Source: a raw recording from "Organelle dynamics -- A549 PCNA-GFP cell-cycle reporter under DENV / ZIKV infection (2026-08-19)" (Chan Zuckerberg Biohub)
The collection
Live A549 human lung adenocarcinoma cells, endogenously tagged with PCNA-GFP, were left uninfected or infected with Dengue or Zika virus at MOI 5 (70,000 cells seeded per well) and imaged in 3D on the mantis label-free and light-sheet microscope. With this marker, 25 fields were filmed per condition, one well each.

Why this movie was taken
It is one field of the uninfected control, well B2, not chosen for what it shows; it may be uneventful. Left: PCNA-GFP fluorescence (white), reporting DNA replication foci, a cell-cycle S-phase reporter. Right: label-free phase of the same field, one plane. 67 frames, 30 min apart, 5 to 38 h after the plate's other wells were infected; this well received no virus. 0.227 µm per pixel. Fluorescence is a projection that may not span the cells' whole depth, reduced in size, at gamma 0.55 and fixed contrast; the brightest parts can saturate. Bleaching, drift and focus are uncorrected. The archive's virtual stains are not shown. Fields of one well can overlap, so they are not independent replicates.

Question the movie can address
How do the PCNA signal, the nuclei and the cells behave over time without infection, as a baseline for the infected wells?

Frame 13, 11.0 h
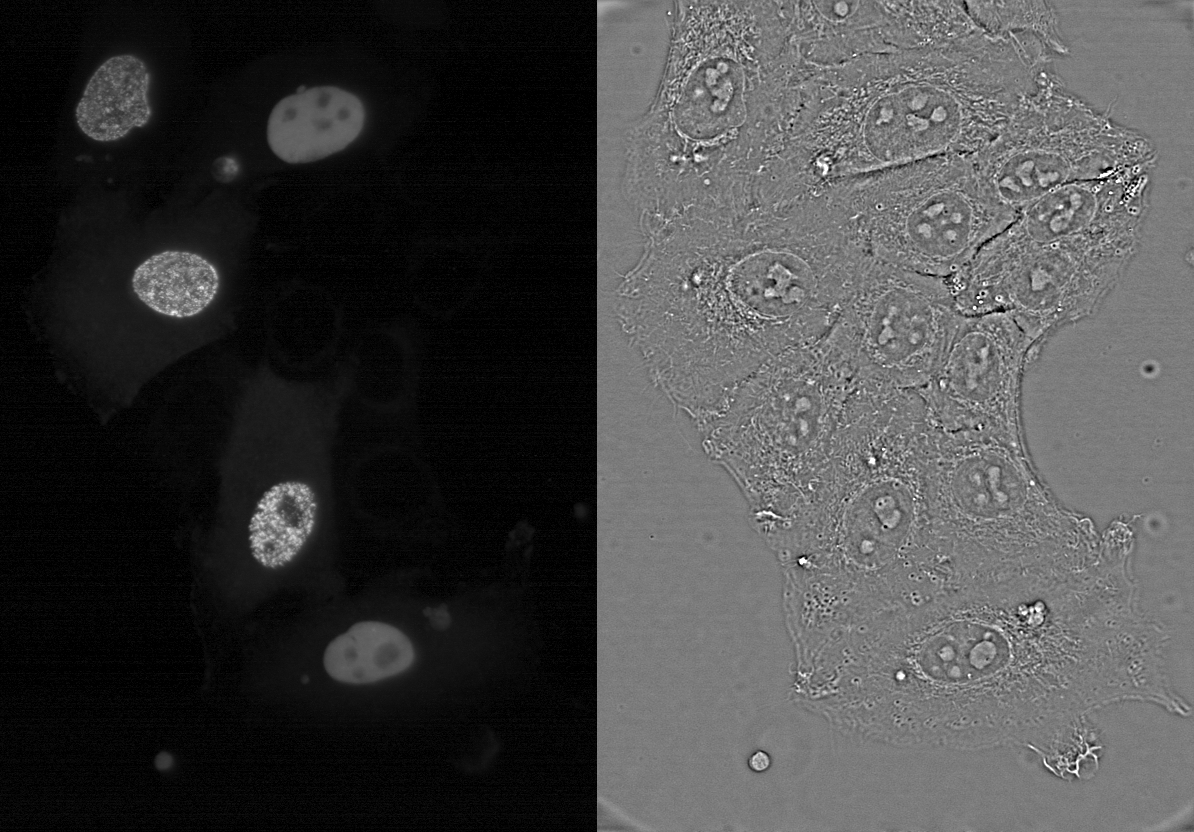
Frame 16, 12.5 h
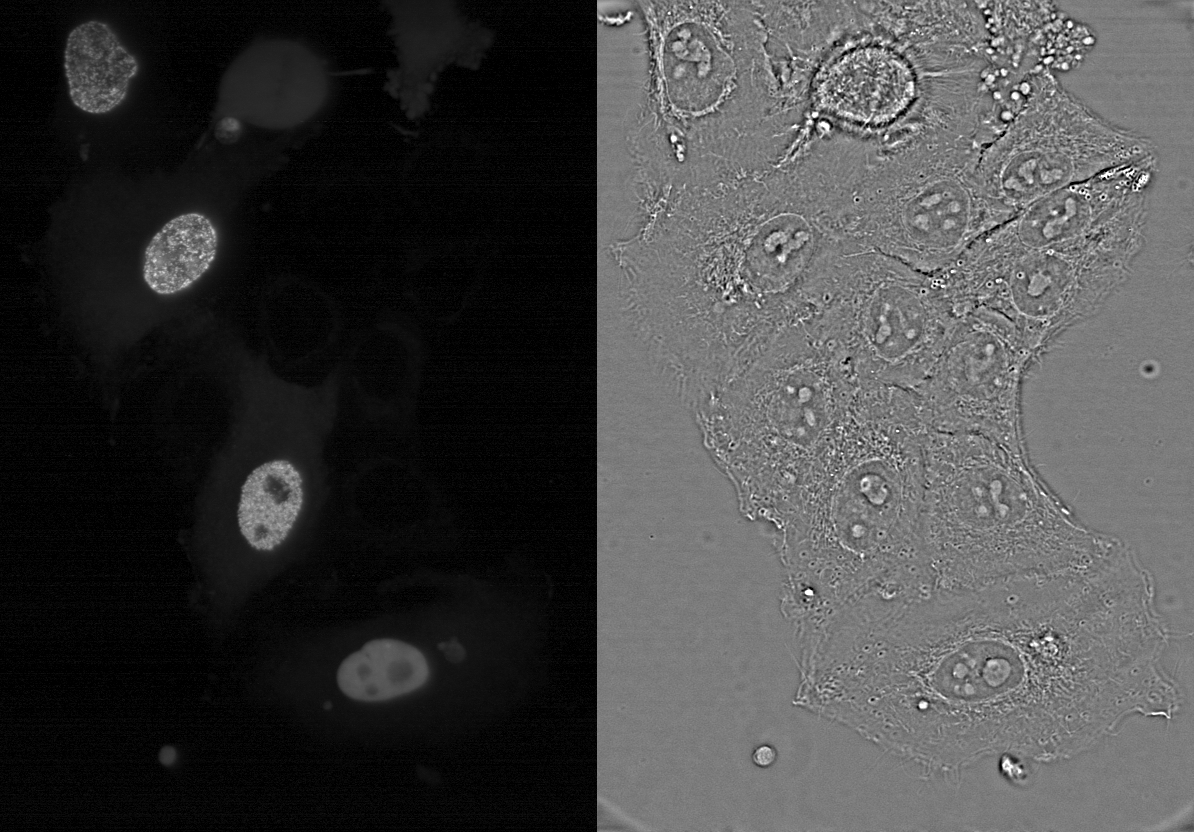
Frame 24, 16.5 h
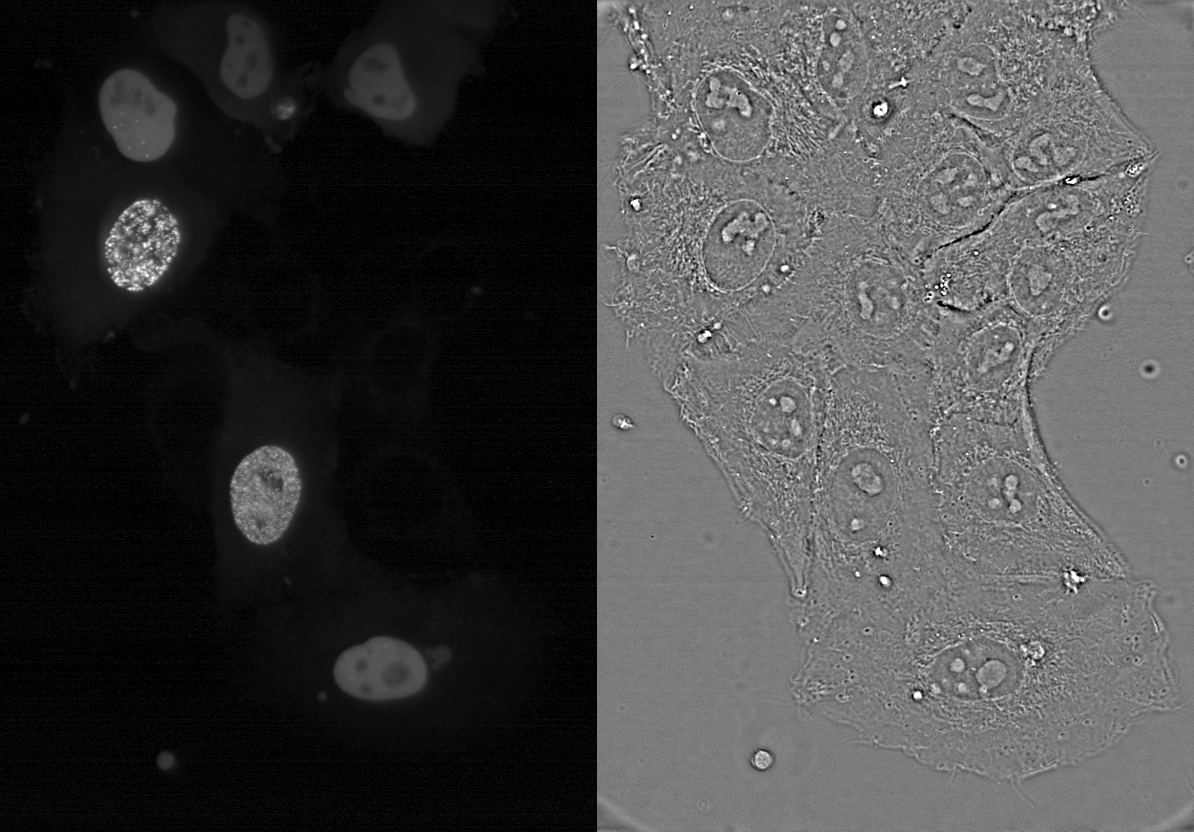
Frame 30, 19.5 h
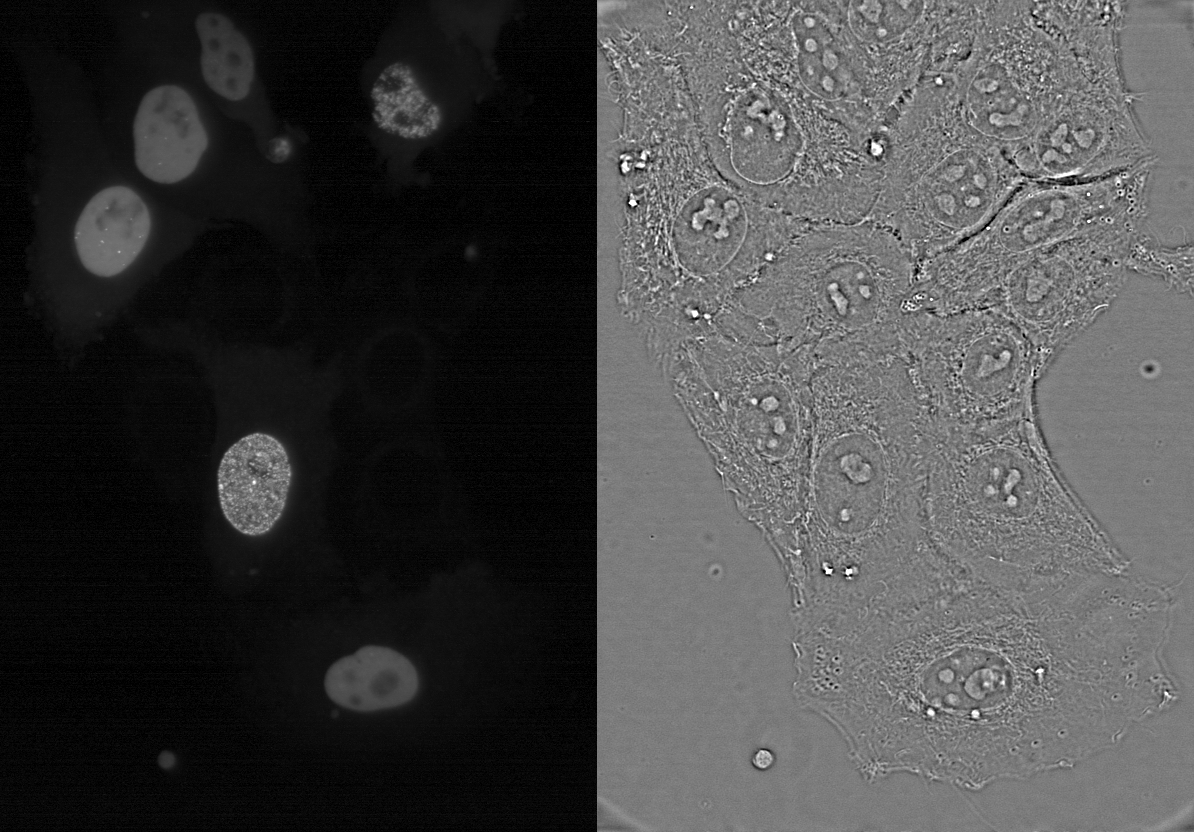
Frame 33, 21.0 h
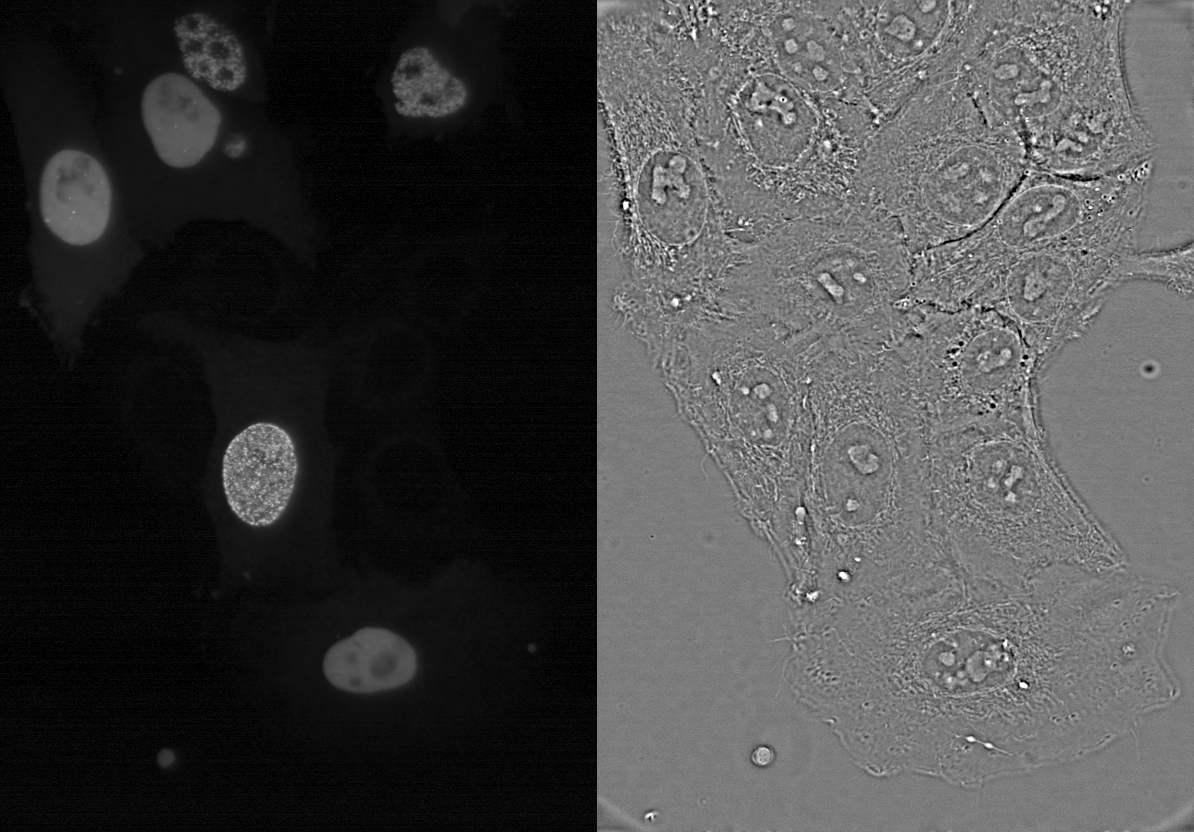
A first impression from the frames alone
S phase opens with bright coarse PCNA foci that dissolve into fine speckle, then coarsen again. Seen: each nucleus goes from smooth PCNA to bright, fairly coarse, nucleolus-sparing foci within about 30 min to 1 h. In the three followed long enough, these become a dense fine speckle over hours, and in two of them the speckle is seen coarsening into the late pattern. Known: the textbook order starts with many fine foci and ends with few large ones, so a coarse first stage is not expected. Inference: the first origins may fire in a few strong clusters that load much of the free clamp, before later origins fire and share it out. Optical blur of fewer forks on a low background, or small early-G1-like nuclei, could exaggerate the coarseness.

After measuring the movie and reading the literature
DNA copying opens in sharp, high-contrast spots
In 28 of 28 uninfected cancer-cell nuclei caught starting to copy their DNA, the copying clamp PCNA first stood out in sharply contrasting spots, faded over two to four hours to a low-contrast speckle of about the same grain, and in those followed to the end later gathered into large spots.

In these A549 nuclei S phase does not open with a faint fine pattern that steadily strengthens. PCNA switches within 30-60 min from smooth, through a few sparse dots, to bright nucleolus-sparing foci. This then fades to a low-contrast speckle before late foci form. All 28 detected control onsets and all 7 in infected wells show the early peak and fall. Median contrast goes 0.10, 0.36, 0.21 and back to 0.41 at -1, 0, +4 and +14 h, and 7 of 7 fully tracked S phases have the trough and second peak.

The first reader's wording 'coarse, then fine' needs narrowing. With noise removed, contrast falls about equally at every scale, and the coarse-to-fine ratio is smaller later in only 1/23, 7/22 and 8/20 nuclei at +1, +2 and +4 h. Correlation width narrows slightly by +4 h, 0.37 to 0.32 µm in 18/20, after first widening. The eye reads high contrast as coarseness.

The cause is untested: forks, DNA synthesis and free clamp are invisible here. The proposal that early clusters take much of the free clamp is not supported, since low-percentile signal rises at onset. Sharing-out is possible: the brightest level falls to 0.64 by +4 h in 20/20 nuclei. But it falls in only 14/23 at +1 h, while mean signal rises 8%, and nuclei are 20% larger at +4 h. Broad bright regions stay in place for 2 h (own match above another nucleus in 7 or 8 of 8), though nucleoli inflate this match. I favour early regions lighting first with neighbours filling in, about 45%. Optical crowding, about 25%, is a serious rival.

Could projection produce it? Not the onset-locked sequence itself, but its size can be exaggerated. Total signal jumps 27% in one frame, as a maximum projection would give, and overlapping foci in depth would lower contrast. A simulation of fixed-brightness crowding fails to lower the bright tail, but its blur was narrower than the data. Averaging over nuclei cannot create it because it is seen singly. Saturation affected 1 of 25 onset nuclei. All controls share one well.

The record is silent. PMC11311332 already reports a steep onset rise, then a plateau or decrease for about 2 h and a second rise of edge-filtered PCNA in HeLa. PMC3447815 instead describes steady early growth. What remains new is a per-nucleus, scale-resolved account in another cell line: a useful baseline and a caution that contrast can mimic focus size.

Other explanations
1. Optical and projection crowding: more unresolved foci of similar size and brightness overlap (about 25%). For: grain hardly changes, all bands fall together, p99 holds for the first hour, mean rises, and the signal behaves like a maximum projection. Against: p99 later falls to 0.64 in 20/20; fixed-brightness simulation raises it. That simulation had a narrower blur than the data (half-width about 0.9 against 1.6 px), so it is qualitative only.
2. PCNA per fork changes (early over-loading or slow unloading), fork number similar (about 15%). For: p99 falls by +4 h, a uniform fall across bands. Against: does not explain sparse dots filling in. Not separable here.
3. Nuclear growth or flattening alters projected brightness (about 12%). For: area +20% in 20/20 at +4 h. Against: at +2 h area is only +4% yet CV is already 0.6 of onset in 22/22.
4. Saturation, bleaching, defocus or small nuclei (about 3%): few near-saturated pixels, contrast later recovers, large nuclei show it too. Apparent 12% nuclear shrinkage at onset (23/23) was a threshold artefact (0.99 with fixed threshold).

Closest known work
Nearest: PMC11311332 (opened). HeLa, mCherry-PCNA, maximum projection of 3 planes: Sobel-filtered PCNA rises steeply at onset, shows 'a plateau or decrease lasting approximately 2 h', then rises through mid S. Text cites Figure 1F for it (figure not seen). Same: rise, early dip, second rise. Left as new: the early fall is strong and counted per nucleus in A549 (CV to about 0.6 in 22/22 by +2 h), affects all spatial scales alike, and p99 falls later than contrast.
PMC4829661 (opened): fork number rises with tau 15 min, clusters merge until 2.8 h; matching time scale, no PCNA contrast in the passages read.
PMC3447815 (opened): foci number and volume rise steadily in early S; no initial peak; synchronised HeLa.
PMC4829660 (opened): foci counts in early, mid and late S; early S not subdivided.
PMC5464964 (opened): PCNA granularity maximal at S end; no early peak in passages read.
PMC4448323 (opened): early S as small, equally distributed foci.
PMC2851568 (opened): synthesis spreads to adjacent foci; fits filling-in.
PMC8501952 (opened): TICRR degraded on S entry; possible cause, untested.

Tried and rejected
Focus counting by local maxima: stays near 0.45 per square µm, resolution-limited (slightly lower later in 14/21). Coarse-to-fine band shift: not found. Nuclear shrinkage at onset: threshold artefact. One-frame PCNA import from the 27% jump in total: cytoplasmic ring did not fall at that frame (1.04), so probably projection. In simulation, sharing a fixed pool over more sites lowered contrast and p99 but did not narrow the grain, only de-clustering did. Infected versus control: too few. Field overlap: inconclusive.

